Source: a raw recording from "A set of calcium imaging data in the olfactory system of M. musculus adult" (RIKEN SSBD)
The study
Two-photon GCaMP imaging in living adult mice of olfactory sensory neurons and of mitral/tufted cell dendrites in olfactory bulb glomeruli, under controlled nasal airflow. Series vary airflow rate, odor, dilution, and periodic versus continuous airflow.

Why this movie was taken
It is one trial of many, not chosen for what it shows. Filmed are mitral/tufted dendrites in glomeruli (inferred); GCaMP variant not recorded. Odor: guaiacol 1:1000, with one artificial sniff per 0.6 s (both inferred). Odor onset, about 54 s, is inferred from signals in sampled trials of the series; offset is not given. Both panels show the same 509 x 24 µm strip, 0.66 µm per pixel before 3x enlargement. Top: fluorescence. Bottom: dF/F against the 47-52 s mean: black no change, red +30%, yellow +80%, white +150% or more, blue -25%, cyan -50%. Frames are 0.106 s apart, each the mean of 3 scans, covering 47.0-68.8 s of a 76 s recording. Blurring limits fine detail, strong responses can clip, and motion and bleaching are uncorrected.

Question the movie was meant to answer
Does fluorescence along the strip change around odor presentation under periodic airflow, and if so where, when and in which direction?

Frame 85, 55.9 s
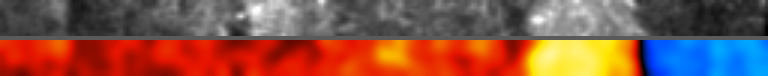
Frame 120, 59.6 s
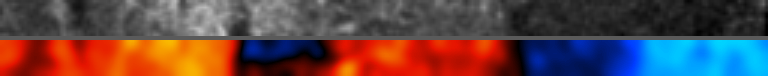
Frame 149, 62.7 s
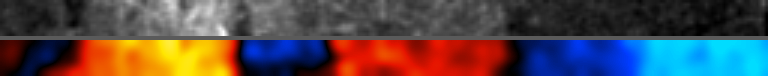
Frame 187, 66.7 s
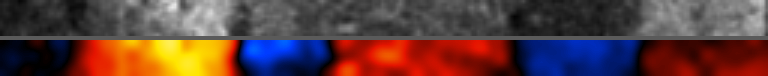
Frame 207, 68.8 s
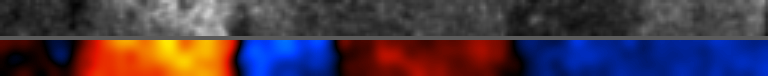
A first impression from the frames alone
The glomerulus most strongly driven by airflow loses its rhythm one sniff after odor reaches its neighbour, then recovers in steps. Seen: the last normal pulse reaches about +35% at the first odor sniff, when the abutting glomerulus already fires. Calcium then drains to about -45% with no sniff pulses until about 63.6 s. Successive sniffs then peak near -35%, -20%, 0 and +10-15%, and finally about +30%. Known: suppressed mitral/tufted calcium usually accompanies reduced glutamate input (PMC8059884, cited in the notes). Inference: because the first odor sniff is spared, the suppression needs time to build. This could be lateral or presynaptic inhibition, or odor acting on the airflow-sensitive receptors themselves. The stepwise return fits a slowly falling odor or inhibition level read out once per sniff.

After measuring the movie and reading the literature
Odor briefly advances, then silences, an airflow-driven glomerulus
In one trial, the patch of mouse olfactory bulb that pulsed most strongly with each puff of air gave one early pulse when odor arrived, fell silent for about eight seconds, then regained its rhythm over several sniffs, with the returning pulses slightly early.

First, what could not be tested: there were no repeats, blank trials, or flow or valve records, so this is one glomerulus, one odor onset and one recovery in one movie.

Before odor the glomerulus at the cut end of the strip pulses most strongly, every 0.599 s with 7 ms jitter. The first reader saw it give a last normal pulse, fall silent and return in steps. The silence and stepped return are real. The last pulse is not normal.

At the single odor onset it rises one frame, about 110 ms, early. Frame 73 deviates by +1.00 from earlier sniffs; the largest of 68 baseline frames deviates by 0.16. The rise is flat across the glomerulus, so it is not scattered light. The second-strongest airflow-driven glomerulus is exactly on schedule. Against this, 4 of 6 glomeruli, this one included, rise early in that frame, so a valve pressure transient is not fully excluded. The pulse's half-width is normal, though its tail is slow. Still, a sniff already altered weakens the argument that it was spared while inhibition built up.

The second odor sniff fails. From 57 to 63 s modulation is about 1-8% of baseline, possibly bleed-through. Airflow did not stop, since others keep the rhythm. From 63 s strength returns as 4, 12, 26, 51, 72, then about 100%. All 10 returning sniffs are early, by 78 ms falling to 18 ms, against 0 in 10 of 10 baseline sniffs. But growing amplitude alone, simulated with unchanged timing, produces false leads of up to 30 ms, and early returning pulses are narrower. About 12-54 ms remains unexplained, perhaps partly narrowing.

Mechanism is untested. A biphasic odor response, brief excitation then suppression, fits best. Published imaging links mitral/tufted suppression mostly to reduced glutamate input (PMC8059884), favouring sensory-neuron adaptation or odor action on the airflow-responding receptor. PMC8578712 finds suppression persists after GABA-B block, against presynaptic inhibition. The abutting glomerulus is a poor sustained source, being silent by about 58-59 s. If the collapse of pulses at x 0-60 near 60.4 s marks odor offset, silence outlasted odor by about 3 s.

Three-scan averaging and gamma do not make the silence or the recovery lead, but averaging limits the single early pulse to one-frame precision, and black clipping may deepen the silence. Suppressive and biphasic responses are known, and the probable source paper (Iwata et al. 2017, not opened) concerns phase of airflow responses. What remains as possibly new, the joint return of strength and timing, is a lead from one recovery, not a result.

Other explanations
1. Reader's version: the first sniff is spared because inhibition needs time to build. Against: that sniff is already altered. For: full failure comes only from the second sniff, and its half-width is normal. About 15% as stated.

2. Inhibition from the abutting glomerulus. For: it fires in the same frame. Against: it is itself silent by about 58-59 s while the end glomerulus is silent to 63.6 s. The glomerulus at x 90-220 stays near maximum during recovery, so it is no better a source. Unseen glomeruli could be. About 15%.

3. Presynaptic GABA-B inhibition. Against: PMC8578712 reports MT suppressive responses persist under GABA-B block. For: the same paper finds the first inhalation sometimes less affected by the blocker than later ones. About 10%.

4. Airflow faltered or a valve pressure change. Against: others pulse throughout; the second airflow-driven glomerulus shows zero deviation at frame 73. For: 4 of 6 rise in that frame. As cause of the silence about 3%; as cause of the early pulse about 10%.

5. Motion, focus, bleaching, scatter. Against: stable image, full recovery, uniform response. About 2%.

Rivals 1-3 overlap with each other and with the inhibition branch.

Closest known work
Nearest: PMC8059884 (passages opened). Glutamate onto MT cells shows adapting, suppressive and biphasic responses over successive inhalations (biphasic 3.5%, pure suppression 7.2% of glomerulus-odor pairs). Same: excitation then suppression. Left as possibly new: sniff-by-sniff return of an airflow rhythm with early pulses, not in the passages I read.

PMC8578712 (passages opened): MT suppression survives GABA-B block; the first inhalation is sometimes less affected by it. No airflow rhythm described in those passages.

PMC6597857 (passages opened): inhalation-linked MT suppression is uncommon at 0.25 Hz and more prevalent at 2 Hz; transients just after odor are attributed to incomplete clearance.

PMC4672005 (passages opened): MT spike timing compared across concentration and adaptation; not glomerular calcium.

PMC11908152 (passages opened): non-monotonic MT glomeruli linked to high-affinity input and inhibition.

PMC7335155 (passages opened): inhibitory and antagonistic odor effects on OSNs; cites Inagaki et al. 2020 (not opened).

PMC7378796 (passages opened): sniff-locking; says Iwata 2017 found phase advance with increased airflow frequency.

PMC13116878 (passages opened): airflow contributes to a basal map from which glomeruli can be inhibited.

PMC6367436 (passages opened): strong lateral inhibition is scarce.

PMC5890244 (passages opened): sister MT cells differ in polarity.

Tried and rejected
Stopped airflow: rejected, others stay at 0.6 s. Scatter: rejected for the first pulse because the response is flat across the glomerulus; not rejected for the residue during silence. Early sniff: unlikely, from the second airflow-driven glomerulus, though 4 of 6 glomeruli rise in that frame.

Withdrawn: my earlier statement that a growing envelope would push peaks later. Simulation shows the opposite, false leads of up to 30 ms. Withdrawn: that the first pulse is simply longer; its half-width is normal, only its tail is slower. Recovery pulses decay faster (0.19-0.24 s) and the early ones are narrower, so part of the lead may be narrowing.

Averaging, excerpting, display: averaging 3 scans limits single-event timing to about 0.1 s but applied to baseline too, and the simulation includes it. The lead is the same without undoing gamma. Black-level clipping may exaggerate how complete the silence is. Excerpting cannot make the silence; it hides what follows 68.8 s. The strip is not a projection. The glomerulus is cut by the strip's end.

Phases of other glomeruli after odor move in different directions and are noisy (baseline SD 22-43 ms), so they were not relied on individually.

